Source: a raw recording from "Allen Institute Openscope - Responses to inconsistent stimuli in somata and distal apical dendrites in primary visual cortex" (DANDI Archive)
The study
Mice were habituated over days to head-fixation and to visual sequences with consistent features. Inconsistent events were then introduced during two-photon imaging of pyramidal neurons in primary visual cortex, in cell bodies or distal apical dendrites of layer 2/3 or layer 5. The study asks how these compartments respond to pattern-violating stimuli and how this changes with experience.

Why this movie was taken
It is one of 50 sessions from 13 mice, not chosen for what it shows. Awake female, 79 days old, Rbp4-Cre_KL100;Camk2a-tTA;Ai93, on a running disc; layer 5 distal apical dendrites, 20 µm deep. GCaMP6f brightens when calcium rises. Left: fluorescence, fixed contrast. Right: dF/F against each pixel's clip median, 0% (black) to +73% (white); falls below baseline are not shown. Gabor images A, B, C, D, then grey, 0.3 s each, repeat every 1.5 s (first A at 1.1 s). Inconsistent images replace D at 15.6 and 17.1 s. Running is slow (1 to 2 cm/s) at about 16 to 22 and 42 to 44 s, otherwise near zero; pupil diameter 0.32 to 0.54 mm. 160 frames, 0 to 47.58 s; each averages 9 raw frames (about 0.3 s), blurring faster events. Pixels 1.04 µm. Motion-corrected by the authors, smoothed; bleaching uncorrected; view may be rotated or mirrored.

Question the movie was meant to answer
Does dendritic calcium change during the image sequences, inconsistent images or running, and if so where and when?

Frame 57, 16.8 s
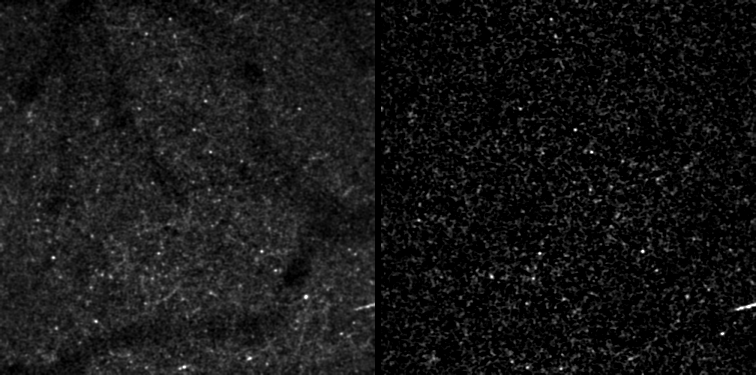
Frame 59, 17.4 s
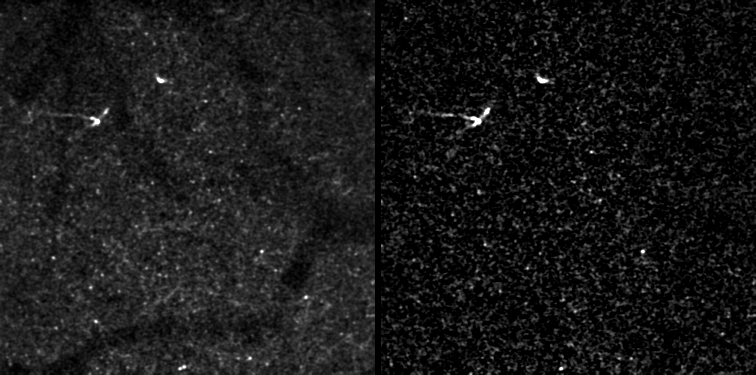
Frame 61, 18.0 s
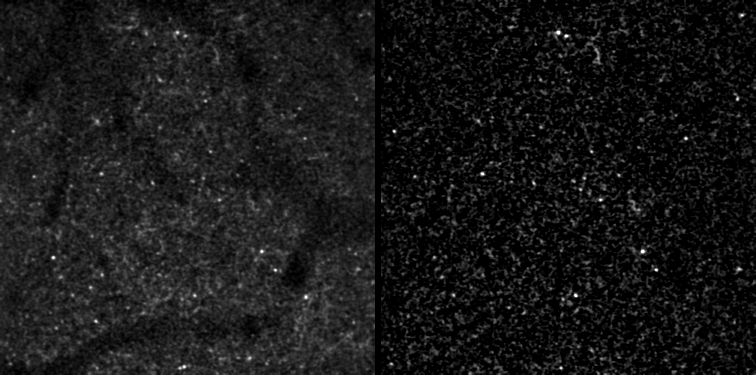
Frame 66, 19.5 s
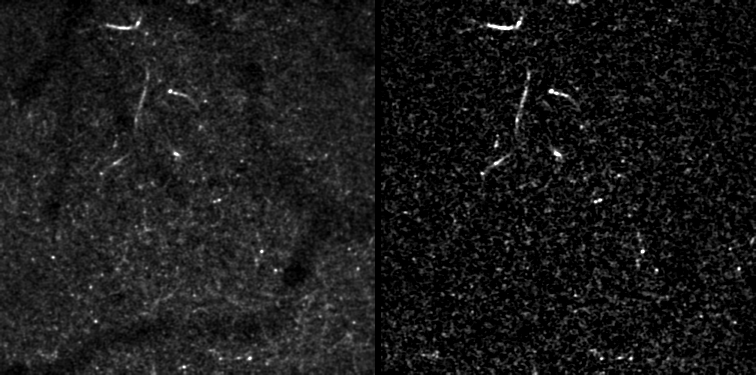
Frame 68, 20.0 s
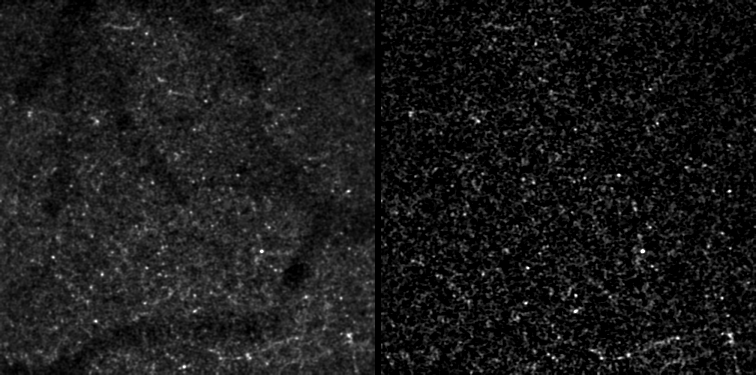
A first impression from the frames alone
The same point-like sites return in separate aroused periods, so the diffuse rise contains a fixed, identifiable population. The notes treat the aroused signal as diffuse and the scattered dots as unspecific. In the close-ups many dots recur at matching positions. The central pair noted at 43.1 to 45.5 s is also visible in part or whole at 17.4 to 20.9 s and at 31.1 s. A point close to the oval gap is bright at 18.9 to 20.3, 32.6 to 32.9 and 42.2 s, and another at 18.0 to 19.5, 43.4 and 45.5 s. They are mostly absent in the quiet frames between. They could be branches, spines or varicosities of particular layer 5 neurons recruited by arousal, with or without running. The main alternative is a repeatable small depth shift bringing the same structures into focus whenever the animal arouses; the vessels and constant bright points look unchanged, but 0.3 s averages cannot exclude this. Site matching is by eye.

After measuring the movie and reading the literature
Same tiny spots brighten whenever the mouse arouses
In one mouse, 251 tiny fluorescent spots in the top layer of visual cortex brightened together in all three alert episodes of one recording, and about half (day 2) and a third (day 3) of those that could be checked brightened again, but whether this is calcium or a tiny focus shift was not directly tested.

What cannot be settled comes first: whether these spots brighten because calcium rises or because the plane shifts slightly needs a z-stack or a calcium-insensitive marker, and neither exists for this movie. The vessel-based substitute is inconclusive. All positive evidence is from one mouse; three movies from two other animals hold no comparable episode.

What is seen is firm. The surface layer brightens three times: at about 16-22 s with slow running, 29-33 s with running near zero, and from 41 s with brief running. In all three, 251 of 435 point sites rise, where shifted maps give nine. Pairwise overlap is 45-72% against about 2%. The sites gain about 44%, their surroundings 12-15%. The first reader's match by eye is therefore right, with corrections: the sites are visible at rest, form the strong end of a graded distribution, and the named central pair is weak in the middle episode.

Across days, of 226 checkable sites 115 rise again on day 2 and 85 on day 3, against 22 and 15 by chance. Fifty-one do so on both days, where 43 would be expected from independent days, so a fixed core is not shown. Day 2 is mixed with a steady decline from the clip start. Day 3, without running, peaks around the pupil rise but overlaps an inconsistent visual flow. The population follows pupil in 3 of 3 sessions (r 0.76, 0.92, 0.73), each close to the best of only 23 circular shifts.

I favour calcium at about 70%. Changes are almost all gains (272 against 9), whereas differences between days of the same field are balanced, and losses away from rising sites hardly repeat. That comparison stands in for a depth shift and is not one. Against calcium, the sites share one time course with little beyond noise, the fine image sharpens in each episode, the arousal map correlates 0.15 with the session 2 difference image, and lumen coefficients are slightly raised.

Averaging, smoothing and fixed contrast treat all frames alike and cannot select recurring sites, but they blur timing and size and may hide fast axial motion. Whether the sites are spines, boutons or thin branches, and which neurons own them, is untested; "particular layer 5 neurons" is not shown.

The nearest opened paper, PMC6974354, already reports locomotion-raised calcium in layer 5 tufts. PMC7318612 describes the axial artefact. The passages read of the dataset's papers do not report this. What is left as new is the recurrence of the same point sites across episodes and partly across days: a new case of a known kind.

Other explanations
1. Repeatable small depth shift as main cause (about 20-25%). For: common time course, similar amplitudes in 3 of 3 epochs, sharper fine image, slightly raised lumen coefficients, image correlation 0.15 with session 2 but not session 3. A posture-linked shift would also recur across days. Against: 272 up to 9 down, while between-day differences are balanced (those differences also contain activity changes and may be larger than a within-session shift, so this is a substitute, not a z-stack); losses away from rising sites overlap only 3-6%, and 0 at z>4.5.
2. Gain or plain scaling of bright points (<3%). For: smooth rise is roughly proportional to brightness. Against: r 0.71-0.77 between epochs after controlling for static brightness.
3. Chance or eye matching (<1%): excluded by shuffles and independent baselines.
4. Large dendritic transients on the same branches (<5%): removal leaves r 0.73-0.79.
5. Inconsistent images (<5% on day 1: none in E2 or E3, metadata). On day 3 they overlap the rise and cannot be separated fully.
6. Blood volume: not separately tested.
7. Display processing: measurements use the left panel with linear fixed contrast, not the median-based dF/F. Smoothing (0.9 px), 75% resize and 9-frame averaging act on all frames alike and cannot choose the same sites in bright frames only; they do blur size and timing, and could hide asynchrony and fast z motion.

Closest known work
Nearest opened: PMC6974354 (passages). Same: locomotion raises calcium in V1 layer 5 apical tufts, with highly correlated branches (r at least 0.92). Differs: individually labelled neurons, locomotion not pupil (arousal named as untracked), no map of recurring point sites. Left as new: the same point sites recurring over arousal episodes, one without running, and partly over 3 days, in 1 mouse.
PMC7318612 (opened, passages): axial motion during locomotion changes brightness of small synaptic structures in mouse V1; this is the main rival, with a vessel marker that this movie lacks.
PMC11281783 (opened, passages): cholinergic axons signal locomotion state and raise L5 responsiveness; possible mechanism only.
PMC10860604 and PMC10192216 (opened, passages): same dataset; no site-by-arousal analysis in passages read.
Not opened (openings only): PMC7427318, PMC10238096, PMC5105162, PMC11888233, PMC9481246: arousal or locomotion signals in axons and boutons, L1 modules, behaviour and drift.

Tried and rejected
- Half-movie recurrence in six movies: r 0.49 here, -0.001 to 0.15 elsewhere; only this movie has episodes in both halves, so not a fair repeat test; replaced by cross-day site tests.
- Wide vessel-zone depth regression: 0.064-0.067 toward session 2 in all epochs, quiet -0.015 to 0.020, about 0 for session 3. This goes against my reading, but the mask held active tissue; lumen-only redo is inconclusive (its mixing control recovers 0.1, 0.2, 0.4).
- Lumen area rose 16-18% in epochs, but the threshold depends on tissue brightness.
- Bead-string (axon) test: residual correlation about 0.02 at 10-40 px; no positive control, so uninformative.
- Size: about 3.2 px wide, with noise itself correlated over about 2 px; structures cannot be told apart.
- Session 2 late window is negative at the sites (-1.44), and sliding windows fall steadily from 2.86 to -1.2: a slow decline, not a neutral null.
- Quiet frames: recurrent sites follow global brightness no better than other puncta (0.58 against 0.61).
- First registration call failed and was redone.

